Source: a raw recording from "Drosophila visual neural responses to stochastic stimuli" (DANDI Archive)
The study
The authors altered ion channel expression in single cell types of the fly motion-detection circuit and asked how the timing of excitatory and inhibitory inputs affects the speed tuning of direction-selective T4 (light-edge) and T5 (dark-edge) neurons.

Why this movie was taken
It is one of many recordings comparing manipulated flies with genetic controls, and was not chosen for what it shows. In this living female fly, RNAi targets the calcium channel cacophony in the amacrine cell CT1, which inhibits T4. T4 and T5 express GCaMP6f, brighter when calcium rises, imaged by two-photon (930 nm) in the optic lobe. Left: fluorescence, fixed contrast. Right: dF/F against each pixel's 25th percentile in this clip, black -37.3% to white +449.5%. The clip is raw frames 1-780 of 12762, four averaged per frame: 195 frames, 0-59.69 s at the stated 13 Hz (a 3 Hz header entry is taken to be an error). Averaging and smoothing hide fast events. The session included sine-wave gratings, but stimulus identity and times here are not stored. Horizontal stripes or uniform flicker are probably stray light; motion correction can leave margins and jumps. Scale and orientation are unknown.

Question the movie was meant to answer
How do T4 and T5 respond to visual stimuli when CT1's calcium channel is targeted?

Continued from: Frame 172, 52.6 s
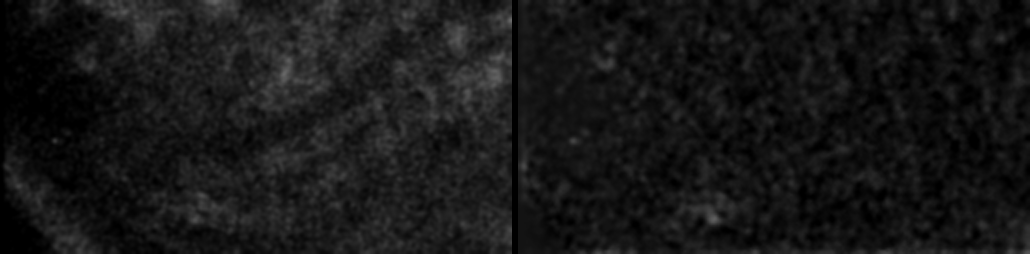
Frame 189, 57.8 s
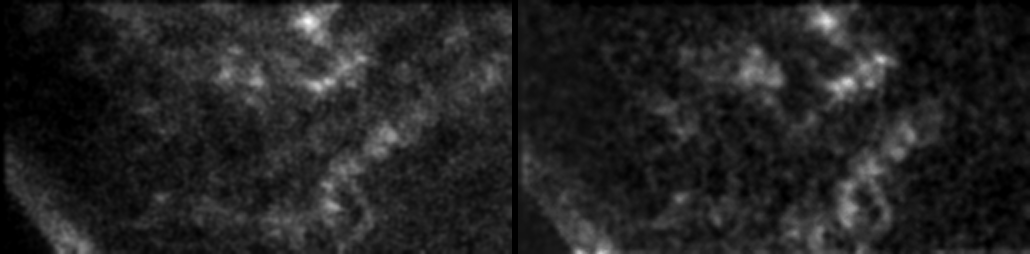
T4/T5 activity builds from near rest into a sustained local response, then switches to a strong response across other parts of the neuropil. By 54.5 s an elongated cluster and a compact, tailed spot near the detached strip are active. The cluster adds a neighbouring branch by 55.4 s, and the spot peaks at 56.0 s and again at 56.6 s. Both stay raised for over two seconds, outlasting usual GCaMP6f decay, so calcium entry probably continues or repeats. Control flies and other knockdown flies are almost silent in these seconds, so this activity is particular to this fly or its imaged columns.

By 57.8 s both have largely faded, while a forked process, a patch beside it and a beaded diagonal band ending in a loop are active. Blurring at 56.9 s suggests focus drift, which may reveal the loop, but such widespread rises favour shared visual input.

Banded responses have now begun near 8.6, 33.2 and 57.5 s, about 24.5 s apart, and control flies respond at all three times. This supports regularly timed visual events. The pattern now closely resembles the first response and only partly the second, so successive events probably differ in direction or position. CT1's effect remains unreadable.

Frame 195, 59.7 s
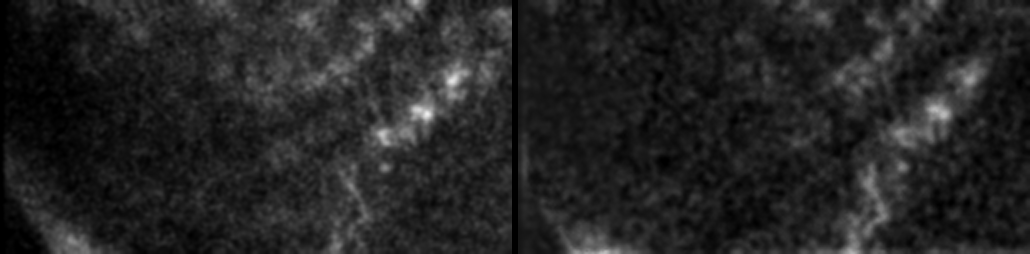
T4/T5 activity again travels outward along the diagonal band as a second active group shuts down. GCaMP6f first strengthens beside the loop by 58.2 s and peaks in the next clump at 58.5-58.8 s. The clump beyond dominates by 59.1 s, and one near the outer tip rises by 59.7 s. The clumps and a small spot beside them hold position while the peak passes between them, so neighbouring columns driven in turn by a moving pattern fit better than sliding. The sequence closely matches 9.2-10.2 s in sites and order, though it runs somewhat more slowly here.

Near the upper margin, the neighbouring patch is largely gone by about 59 s and the compact spot fades more slowly; the forked process outlasts them, then dims, consistent with calcium clearance.

One limb of the loop fades, leaving a winding neurite. Its return with this response suggests it belongs to the driven cells, although its changing outline suggests some focus drift. The recurring, orderly activity suggests direction-circuit drive persists here. Control flies are active at this time too, so CT1's contribution remains unresolved without measured tuning.

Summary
T4 and T5 compute motion by comparing excitation and inhibition across neighbouring visual columns. From other work, CT1 is GABAergic and contacts the base of T4 dendrites [PMC5435463], and its cacophony channels should support transmitter release. Here GCaMP6f reports T4/T5 calcium only; CT1 itself is not seen.

The population was near rest until 8.3 s, then responded strongly from 8.6 s. Activity swept outward along the diagonal band (9.2-10.2 s) and, after a dip near 11 s, along the tissue-edge row (11.4-13.2 s), with about 30% of the neuropil active at 12.6 s. It faded by 16 s at the usual GCaMP6f rate. A fork was active at about 18-21 s, and a weaker edge sweep followed (23.7-25 s). Banded activity returned at 33.2 s, a similar fork at 37-40 s and a broad bout at 46.8-47.1 s. From 57.5 s the first band pattern recurred, again stepping outward.

The main bouts coincide with those of other flies in this dataset, including a CT1-driver control and a no-target RNAi control. They are therefore almost certainly visual. Focus changes contributed in places (13-15, 22.8, 26-27, 46.8 s).

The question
The movie answers this only partly. With CT1's calcium channel targeted, T4/T5 neurons still rest at low relative calcium (7.7, 52.6 s), respond strongly in restricted groups and follow probably moving input in order along retinotopic tissue (9.2-10.2, 11.4-13.2, 58.2-59.7 s). Controls also rest, respond at the same times, and in one case show a similar edge sweep. So no gross loss of responses or constant activity is evident, although dF/F would hide a steadily raised baseline.

Whether CT1 loss changes response size, direction selectivity or speed tuning is not answered. That needs stimulus direction and speed, more flies, matched imaging planes, proof of knockdown, and separation of T4 from T5.

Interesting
1. Banded responses begin near 8.6, 33.2 and 57.5 s, about 24.5 s apart. The third repeats the first almost clump for clump, while the second fills most of the band at once and retreats outward. Successive stimuli probably differ in direction or position. I am confident of the recurrence, less of its cause. Aligning the recording to stimulus logs and mapping receptive fields would test it.

2. Between shared bouts this fly has slow local activity (28.3-32.3, 41.5-44.9, 53.8-56.8 s) while four other flies, two of them knockdowns, are almost silent. It may reflect this fly's imaged columns, spontaneous input or state; it cannot be assigned to CT1. Repeating the stimulus at several depths in more flies would separate these.

3. The detached strip brightens in place near 12, 35 and 58 s, and corresponding tissue in other flies does so at nearly the same times. Chance drift is therefore unlikely; visually driven calcium in that tissue, or movement evoked by the stimulus, could explain it. Filming the legs and imaging a calcium-insensitive reference would decide.

